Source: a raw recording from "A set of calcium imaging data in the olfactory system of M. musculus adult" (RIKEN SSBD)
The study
In vivo two-photon GCaMP imaging of the adult mouse olfactory system (sensory neurons, their axon terminals in glomeruli, and mitral/tufted cells), comparing activity during nasal airflow (natural breathing, artificial sniffing or continuous flow) and during odors at several dilutions.

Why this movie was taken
It is one of several running-wheel recordings of olfactory bulb mitral/tufted cells (dendrites in glomeruli, inferred) expressing GCaMP6f (Thy1 line), brighter when calcium rises. Narrow strips were scanned fast to follow single sniff cycles. Awake natural breathing is inferred from the file name, although the archive title says artificial sniffing. No odor is listed, sniff times are unknown, and running is not recorded. Both panels show the same 497 x 24 µm strip, 0.66 µm per pixel. Top: fluorescence in gray, fixed contrast, lightly smoothed. Bottom: dF/F against the whole-movie mean, blurred by 5 µm: black no change, red +30%, yellow +80%, white +150% or more, blue -25%, cyan -50%. Blue therefore means below this movie's average, not necessarily inhibition. 426 frames, 0.035 s apart, cover 60.0 to 74.9 s of a 480 s recording. Motion and bleaching are uncorrected; a shift of the tissue can mimic a signal change.

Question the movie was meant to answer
Without a listed odor, does calcium change along the strip, where, and with what timing?

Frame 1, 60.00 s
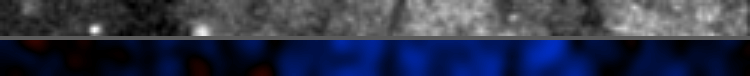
Mitral and tufted cells are the output neurons of the olfactory bulb, and each typically sends a primary dendrite into one glomerulus, where sensory axons expressing the same odorant receptor release glutamate onto it. Periglomerular and short-axon cells shape that input, and the output neurons pass the result to olfactory cortex. Sensory neurons can respond to airflow pressure as well as odor, so in other work breathing alone drives rhythmic bulb activity, and awake mice sniff at about 2 to 12 Hz (PMC7378796). The recording asks whether these neurons' calcium, reported by GCaMP6f, changes without a listed odor, and whether neighbouring glomeruli change together. In cortical neurons GCaMP6f rises in about 50 ms and decays in about 150 ms (PMC7378796), so rapid sniffs should partly fuse, yet could still leave a ripple.

The strip crosses bright, finely textured neuropil patches roughly 50 to 90 µm wide, separated by dark gaps. These are probably glomeruli filled with labelled dendrites, with vessels or unlabelled cells between them. Two compact bright spots just under 10 µm across, at the sparsely labelled dim end and at the edge of its neuropil, could be tufted cell bodies or thick dendrites.

Calcium now sits moderately below its movie average in several central patches, while the dim end and the far bright patch are nearer theirs. The central dendrites may be in a quieter phase, but one frame cannot show inhibition or breathing phase.

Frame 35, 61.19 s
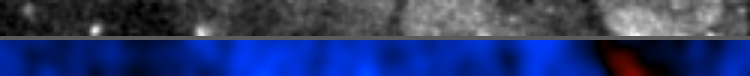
The output neurons' dendrites in the central neuropil patch on the dim-end side of the dark gap show a quick, sniff-rate ripple, the best sign so far of rhythmic drive. Their calcium signal peaks at about 60.21, 60.42, 60.60, 60.74 and 60.88 s, roughly six times a second, within the 2 to 12 Hz range of awake sniffing (PMC7378796). The compact spots carry no such ripple, which argues against the whole tissue rocking through focus, but with no breathing trace the rhythm cannot be assigned to breaths. The bright patch across the gap ripples much less and stays about 10% low while its neighbour holds slightly above average from about 60.6 to 60.9 s, as two glomeruli with different input would.

Between 61.02 and 61.19 s dendrites along most of the strip sink together to about 15 to 25% below average, and the sparsely labelled dim end dims too. The compact spots keep their brightness, so loss of focus explains this poorly. A pause in the drive, with calcium clearing from many dendrites at once, is a better guess. The far bright patch is spared; its slanted edge slides by about 1 µm, which explains its edge gain.

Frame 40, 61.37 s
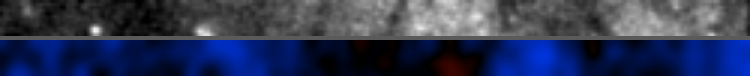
The output neurons' dendrites in both central patches reach the bottom of their shared low and then regain calcium together, probably because sensory drive returns after a brief lapse. Both patches sink to about 30% below average by 61.26 to 61.30 s, then climb to about average by 61.37 s.

A rise within two or three frames fits GCaMP6f reporting a brief volley of spikes, perhaps driven by an inhalation, though no breathing trace confirms that. While the patches were lowest their fine dendritic texture dimmed in proportion rather than blurring, and the compact spots stayed nearly constant. Both facts favour a change of calcium over a change of focus. Neuropil just beyond the bright patch and much of the dim end stay below average, so the gain is not uniform. The far bright patch loses its earlier edge gain as its border slides back by about 1 µm, so a small lateral movement does accompany the recovery.

Because both sides of the gap fall and rise together here, a drive shared by the two glomeruli is more likely than separate input for this event.

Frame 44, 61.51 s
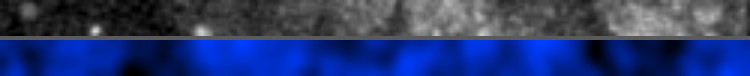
The central dendrites lose their gain soon after acquiring it, as expected if a single volley of spikes was not followed at once by another. Both patches stay near average until 61.40 s, then fade over the next three frames, and by 61.51 s the bright one averages about 20% below the movie mean and the dim-end-side one about 15%.

This pace does not exclude calcium. GCaMP6f decaying over about 150 ms (PMC7378796) would lose roughly half of its way back to the 61.30 s low in 0.1 s, which is close to what the bright patch does. The compact spots and the faint round profile at the dim end, possibly another cell body, flicker only within their frame-to-frame noise, so they do not establish movement in depth.

The rise at 61.37 s therefore remains a plausible small calcium transient, although a single event this brief cannot be tied to a breath.

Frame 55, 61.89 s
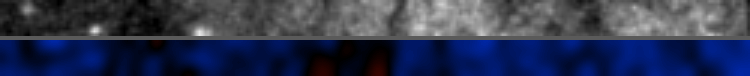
The output neurons' dendrites on the dim-end side of the dark gap are driven rhythmically while those across the gap largely miss the beat. The dim-end-side patch peaks near average at 61.54 to 61.58 s, falls to about 15% low by 61.68 s, peaks again slightly above average at 61.75 to 61.79 s and turns upward once more by 61.89 s. Counting the rise at 61.37 s, its peaks come about 0.2 s apart, as fast sniffing would produce. The dimmer neuropil beyond it follows the same beat. The bright patch stays roughly 25% below average until 61.86 s, with only small bumps, and recovers to about 10% low only at the end.

Two glomeruli whose sensory inputs differ in sensitivity to each breath could behave this way. The falls between peaks are no faster than GCaMP6f can follow, and the compact spots do not share the beat, so movement in depth is a weaker explanation. Strides on the wheel could have a similar tempo (PMC7046600), so the source of the rhythm is still a guess.

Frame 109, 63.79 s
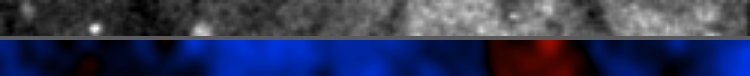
The output neurons' dendrites show their broadest gain so far, and the sharpest split falls beyond the bright central patch rather than at the dark gap. The gain begins in the patch on the gap's dim-end side at 61.93 s, includes the bright patch and the outer dim-end-side neuropil by 62.10 s, reaches the far bright patch by 62.52 s, eases around 62.77 s and spans nearly the whole strip at 63.16 s, roughly 10 to 15% above average. It is lost by 63.44 to 63.47 s. A run of breaths summing under GCaMP6f decay could recruit several glomeruli together, and the dim-end-side neuropil keeps its quick ripple, about six peaks a second, on top of the gain. The sparsely labelled dim end rises too, perhaps through fine dendrites or light from out-of-focus neuropil.

The dimmer neuropil between the two bright patches keeps its own schedule. It stays about 10% below average until 62.9 s, joins the common rise only around 63.16 s, then holds 5 to 10% above average from 63.54 to 63.79 s while the dim-end-side dendrites fall up to 18% low. Compact bright profiles there brighten in proportion to the rest of the patch, so their entering focus is not needed to explain the gain. It probably belongs to a glomerulus with different input timing.

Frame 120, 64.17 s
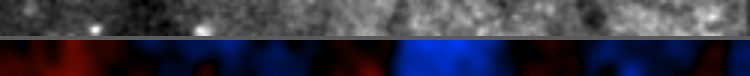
The output neurons' dendrites again divide at the dark gap, with no shared wave along the strip. The bright central patch sinks to about 20% below average by 64.14 to 64.17 s, deepest beside the gap, while the lower part of the patch across the gap edges above average. This repeats the 61.89 s arrangement, as two glomeruli with separate input would.

The dimmer neuropil loses most of its gain in a single frame, between 63.79 and 63.82 s, and then hovers near average. So sudden a step is hard to assign to calcium clearance alone, although its compact profiles stay visible.

The sparsely labelled dim end climbs from 64.03 s to slightly above average, perhaps through calcium in scattered dendrites or out-of-focus light. A bright structure appears beside the gap only at 63.86 s, too briefly to be neuronal activity. The dim-end-side patch still rises and falls every 0.1 to 0.2 s, but three uneven bumps do not by themselves establish a breathing rhythm.

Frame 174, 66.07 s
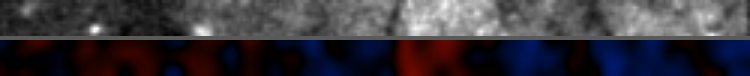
The output neurons' dendrites on the two sides of the dark gap now take turns, which is good evidence for separately driven glomeruli. The dim-end-side neuropil leads, 5 to 13% above average for most of 64.4 to 64.9 s, while the bright central patch sits at or slightly below its mean. The bright patch then rises to 15 to 20% above average and holds there from 64.98 to 65.36 s. Outer dim-end-side neuropil and, later, the far bright patch share this gain, but the patch directly across the gap is raised only 2 to 9%. A plateau of about 0.4 s suits GCaMP6f summing several volleys.

A shorter rise follows in the bright patch, from average at 65.57 s to about 25% above at 65.71 to 65.75 s, with a weaker gain in the dimmer neuropil beyond it while the far bright patch stays at average. It falls to under 10% by 65.82 s and leaves about 5% at 66.07 s, mainly beside the gap. This fits one brief volley, but the patch's fine texture also changes at the peak, so either a different subset of its dendrites is active or a small movement contributes. Sensory input during breathing could drive both rises, though which breaths is unknown.

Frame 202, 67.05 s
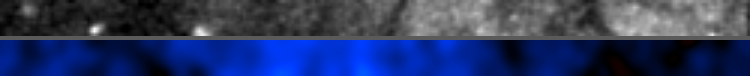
The output neurons' dendrites rise almost together and then switch off in sequence, reaching a deep low in the neuropil on the dim-end side of the gap. The bright central patch has lost its earlier gain by 66.38 s. Between 66.52 and 66.63 s most of the strip reaches roughly 10 to 20% above average, with the dimmer neuropil highest and the far bright patch last, at 66.63 s, while the patch beside the gap gains little. That patch falls first, to about 17% low by 66.84 s, when the bright patch is still slightly raised. All the central dendrites then decline together from 66.91 s, and the dim-end-side neuropil is about 25 to 30% low at 67.05 s. The far bright patch stays close to average.

Losing calcium over 0.1 to 0.4 s is within GCaMP6f's reach if drive lapses, perhaps in a pause between breaths. The compact spots hold their brightness and the neuropil's fine texture dims in proportion, so loss of focus is an unlikely main cause, even though the sparsely labelled dim end follows. The dimmer neuropil gains alone at 66.24 s, again hinting at independent timing. A drop in excitation is sufficient; nothing here shows inhibition.

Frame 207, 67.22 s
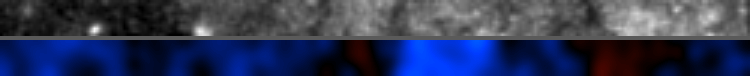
The output neurons' dendrites on the dim-end side of the dark gap now regain signal alone, which makes this one of the clearer hints that the two glomeruli are driven separately. Both patches first sink together, to a little over 30% below average by 67.12 to 67.15 s, the same depth as the 61.30 s low, as if calcium had fallen to a common floor. The dim-end-side patch then climbs within two frames to about average, slightly above it beside the gap, while the bright central patch stays about 30% low right up to its borders. So quick an onset fits GCaMP6f reporting a spike volley, perhaps from sensory input during an inhalation that failed to excite the bright patch.

The compact spots keep their places and their brightness through both the low and the recovery, which argues against sideways sliding and against a large change of focus. The far bright patch's small gain includes its dark border, as a slightly shifting edge would, so minor movement is present.

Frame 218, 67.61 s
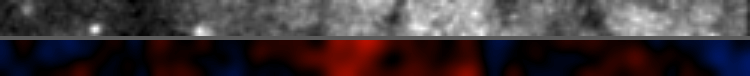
The output neurons' dendrites on both sides of the dark gap climb out of their shared low in beats, the dim-end-side patch one beat ahead. The dim-end-side patch peaks at 67.22, 67.40 and 67.57 s, about 0.17 s apart or nearly six a second, each peak higher than the last, until it is about 10 to 20% above average at 67.57 to 67.61 s. It dips only partly between peaks, at a pace GCaMP6f decay allows. This staircase looks like successive volleys summing, as rapid sniffs could produce.

The bright patch ignores the first beat, staying about 30% low through 67.33 s. It joins the second, jumping to about 6% low by 67.43 s, slips to 15% low, and reaches average at 67.57 to 67.61 s with the third. A lag of one whole beat is too long for a simple difference in response latency; the bright patch's glomerulus more probably needed a stronger or repeated input.

The compact spots stay constant, arguing against movement, although the gap between the patches brightens with them through spread of light. The far bright patch hardly changes, so this is not a strip-wide wave.

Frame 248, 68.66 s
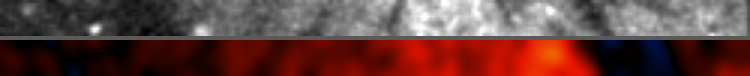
The dendrites in the dimmer neuropil between the two bright patches now give the strongest candidate for calcium activity in a single glomerulus, surpassing the bright central patch's 65.75 s peak. They sit near average at 67.78 s, jump within 0.15 to 0.2 s to about 35% above it across the patch, with roughly 50% at its core, hold until about 68.10 s and fade to about 10% by 68.45 s. That rise and decline suit GCaMP6f reporting a burst of spikes. The rest of the strip gains only 5 to 15%. A second rise, equally large, follows at 68.66 s, so strong sensory input may be arriving repeatedly, about 0.7 s apart and so spanning several of the quicker beats, though two events establish no slow rhythm.

The second rise includes the bright central patch, about 20% above average, and more weakly the dim-end-side neuropil, whereas the far bright patch stays near average across its dark border. Shared input could recruit neighbouring glomeruli this way. The bright profiles in the active neuropil gain in proportion to the whole patch and the compact spots hold still, so movement in depth is not needed to explain either rise.

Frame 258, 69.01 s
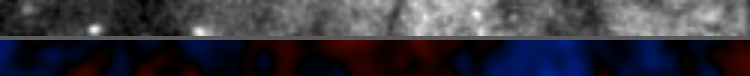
The dendrites in the dimmer neuropil between the bright patches lose their second calcium rise, while the bright central patch holds on longer, which supports separately timed activity in two glomeruli. The dimmer neuropil stays about 35% above average across the patch through 68.73 s, falls to average by 68.90 s and is about 10% below at 69.01 s. The bright patch dips to about 10% at 68.76 s, recovers to 17% at 68.87 s, and at 68.90 to 68.94 s is raised alone, with sharp limits at both borders, before fading to near average.

The ordered fall over about 0.2 s has the pace of GCaMP6f clearing after spiking stops. The dim-end-side neuropil lost its 68.66 s gain within a few frames but regained it at 68.80 s, so that gain was probably one peak of its quick ripple rather than part of the dimmer neuropil's larger burst. No third rise has followed in the dimmer neuropil yet.

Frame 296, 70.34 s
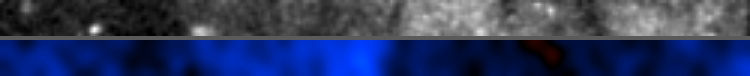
The output neurons' dendrites end this interval with calcium draining from the dim-end side of the dark gap while the bright central patch is still close to average. Outer dim-end-side neuropil is raised about 10 to 15% from 69.78 to 69.96 s, and the portion beside the gap is near or slightly below average at 70.13 to 70.17 s. By 70.34 s that portion averages almost 30% below, the bright patch across the gap only about 7%. The loss takes about 0.2 s, fast for GCaMP6f but of the order its decay allows when drive stops. The compact spots keep their brightness, so movement in depth is unlikely to be the main cause, although the sparsely labelled dim end dims too. Inhibition is not shown.

Before this, the bright central patch is raised about 10% from 69.15 to 69.36 s, slightly low around 69.6 s and 10 to 20% up from 69.96 to 70.24 s, ending sharply at both borders while the neuropil beside it across the gap slips below average. Rises lasting 0.2 to 0.3 s that stop at the patch's borders fit volleys reaching one glomerulus. The dimmer neuropil shows no third rise, weakening the suggestion of strong input every 0.7 s.

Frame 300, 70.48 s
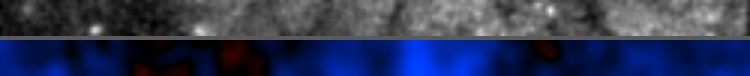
The output neurons' dendrites on either side of the dark gap change in opposite directions. Those on the dim-end side sink slightly further at 70.38 s, then recover mostly between 70.41 and 70.45 s. The recovery begins in the outer neuropil, which ends near average, while the part beside the gap is still about 10% low. Over the same frames the bright central patch fades progressively from slightly low to about 20 to 30% below average, with the deepest loss right at the gap.

This exchange of lows excludes a simple strip-wide dimming. Two glomeruli could produce it, one receiving a fresh volley while calcium clears from the other. The bright patch's fine texture dims in step with its brightness and the dark gap stays in place, which favours calcium over focus, but the faint round profile at the dim end also weakens at 70.48 s, so some movement cannot be excluded. The dimmer neuropil keeps two compact bright profiles, possibly cell bodies or thick dendrites, that stand out from their surroundings, with no third rise of the patch as a whole.

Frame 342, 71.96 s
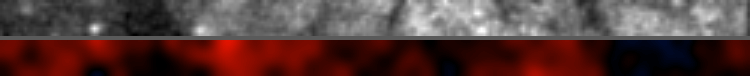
The output neurons' dendrites on the dim-end side of the dark gap now show their clearest rhythmic activity rather than a steady plateau. They pass average at 70.6 to 70.76 s and from then on ride a gain that rises and falls about six times a second. The part beside the gap peaks at 70.76, 70.94, 71.11, 71.25 and 71.43 s and returns close to average between peaks, for example at 71.18 and 71.36 s. Only from about 71.6 s does the gain fuse into a hold about 15% above average. Rapid sniffs arriving at about 6 Hz, partly fused by GCaMP6f decay, would give this pattern. The compact spots show no such ripple, which makes rocking of the tissue a poor explanation, though the breaths themselves were not recorded.

The bright central patch swings more slowly: about 13% low at 70.73 s, raised at 70.97 s, slightly low at 71.22 s, raised again at 71.32 s and about 17% at 71.46 s, low at 71.64 s and up at 71.81 s. Its larger rises skip some of its neighbour's beats, as a glomerulus less sensitive to each breath might.

The dimmer neuropil gains at 70.80 to 70.97, 71.25 to 71.32 and 71.92 to 71.96 s and is lowest at 71.64 s. The far bright patch shows no matching rise, which argues against one strip-wide drive.

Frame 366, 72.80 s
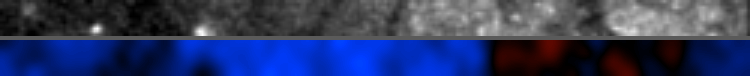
The output neurons' dendrites in the bright central patch probably go through one more modest calcium transient. They rise to about 20% above average, hold it from 72.03 to 72.20 s, then fade stepwise to average by 72.41 s, a pace that suits GCaMP6f decay. Much of the strip shares the onset, but the neuropil just across the dark gap gains only about 10% and is already about 10% low at 72.38 s, when the bright patch is still slightly raised. This supports separate drive to the two sides. The long dim-end-side gain also ends, its outer part easing to average by about 72.4 s.

Between 72.66 and 72.80 s, dendrites on both sides of the gap drop together, to about 30% low on the dim-end side and 20% low in the bright patch. The sparsely labelled dim end dims too, but the compact spots keep their brightness and the dimmer neuropil and far bright patch are spared. Loss of focus should have dimmed the spots, which lie among the neuropil that falls most, so a lapse in drive with calcium clearing from one group of glomeruli is the likelier cause. The drop is near the limit of GCaMP6f's speed; inhibition could hasten it but is not shown.

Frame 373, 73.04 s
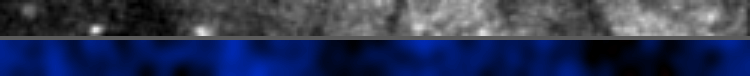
The output neurons' dendrites beside the dark gap pass through one of their deepest lows, then recover almost together, the dim-end-side patch about one frame before the bright central patch. The dim-end-side neuropil sinks to about 35% below average by 72.90 to 72.94 s, starts back at 72.97 s, and is near average beside the gap at 73.04 s. The bright patch is still about 30% low at 72.97 s and climbs to about 10% low by 73.04 s. The low settles at nearly the same depth as those at 61.30 and 67.15 s, as expected when calcium drains to a common floor during a lapse in drive, and a quick recovery would then mark the next effective input, perhaps an inhalation.

The order matches 67.61 s, but the lag is only about 0.03 to 0.04 s here, short enough for different input latencies in two glomeruli and too short to measure well at this frame rate. The compact spots stay bright while the neuropil's texture dims in proportion, so tilted tissue leaving and re-entering focus is a weaker explanation.

Dendrites in the dimmer neuropil lose their small gain over about 0.1 s and end about 10% low, so the earlier sparing was brief.

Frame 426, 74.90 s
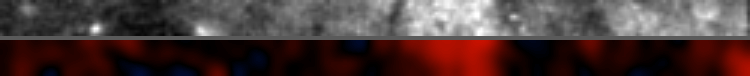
The output neurons' dendrites in the bright central patch end the movie with a convincing calcium rise, best explained by input to one glomerulus. The patch first rises briefly alone, about 10% above average at 73.22 to 73.29 s, and is about 15% low at 73.67 s and near or slightly below average until 74.16 s. It then builds to about 10% by 74.27 s and jumps to about 30%, more at its core, at 74.51 to 74.58 s. It drops within two frames to about 15% and holds there to 74.90 s, keeping about half its peak. The build-up suits GCaMP6f summing repeated spikes, perhaps over several breaths.

By the end the gain stops sharply at both borders while neighbouring dendrites are near average. The compact spots do not brighten with it, so focus explains it poorly, although a weak rise shared by the sparse dim end from 74.20 s accompanies its onset.

The outer dim-end-side neuropil dips repeatedly, to about 25% low at 73.50 and 73.67 s and 13% low at 73.85 s, about 0.17 s apart, so the quick ripple continues there.

Without a listed odor, calcium therefore probably changes glomerulus by glomerulus, on top of a ripple near 6 Hz that is strongest on the dim-end side and absent from the compact spots. Its rate fits rapid sniffing, but no breathing trace confirms it.

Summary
Mitral and tufted cells carry olfactory bulb output, and each typically extends a primary dendrite into one glomerulus, where sensory axons excite it. In other work, airflow alone can drive this input (PMC7378796). The strip's textured neuropil patches are probably glomeruli, with GCaMP6f reporting dendritic calcium.

Three kinds of change overlap. A quick ripple of about six peaks a second runs through the whole movie, strongest in the neuropil on the dim-end side of the dark gap, weaker in the bright central patch, and absent from the compact bright spots. Slower rises belong to single patches: the bright central patch at 64.98 to 65.36 s, 65.75 s and from 74.51 s, and the dimmer neuropil beyond it at 67.92 to 68.10 and 68.66 to 68.73 s, averaging 35% with about 50% at its core. Shared lows return at 61.3, 67.1 and 72.9 s, taking both patches beside the gap to about 30 to 35% below average; a partial one at 70.4 s takes first the dim-end side and then the bright patch. The far bright patch is nearly spared.

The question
Yes, with an unproven cause. Without a listed odor, calcium probably changes both patch by patch and rhythmically. The dimmer neuropil's rises and the bright patch's final gain stop at patch borders, and fine texture in the dimmer neuropil brightens in proportion at its first peak, as calcium would make it.

The ripple has a typical interval of about 0.15 to 0.2 s, within the awake sniffing range of 2 to 12 Hz (PMC7378796). The bright patch trails the dim-end-side patch by about 20 ms on average. Similar peaks near 5 to 6 Hz occur in at least two of three sister recordings. Breathing was not recorded and strides can have a similar tempo (PMC7046600), so sniff-locking is likely but not shown.

The fast falls are not too fast for GCaMP6f, which decays over about 150 ms in cortex (PMC7378796), though some are near its limit. In the deepest lows the compact spots keep their brightness within a few percent, so loss of focus is an unlikely main cause. Small movements of about 1 µm do occur at patch edges. Inhibition is not shown.

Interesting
1. The near-6 Hz ripple is strong on the dim-end side and nearly absent from the far bright patch. Glomeruli may differ in airflow sensitivity. I am fairly confident of the rhythm, and moderately of sniffing as its source. A breathing sensor with wheel encoder, then naris occlusion, could test this.

2. After the 67.1 s low, the dim-end-side patch recovers in beats at 67.22, 67.40 and 67.57 s, and the bright patch joins only at the second. Its glomerulus may need stronger or repeated input, or may be held back by local inhibition. My confidence is moderate for the order and low for the cause. Blocking local inhibition while recording breathing could separate these.

3. The shared lows reach nearly the same floor each time. A skipped or weak breath, letting calcium drain, could explain them; a brief inhibitory signal is the rival. My confidence is moderate that they are calcium. A calcium-insensitive red reference and a breathing trace would decide.

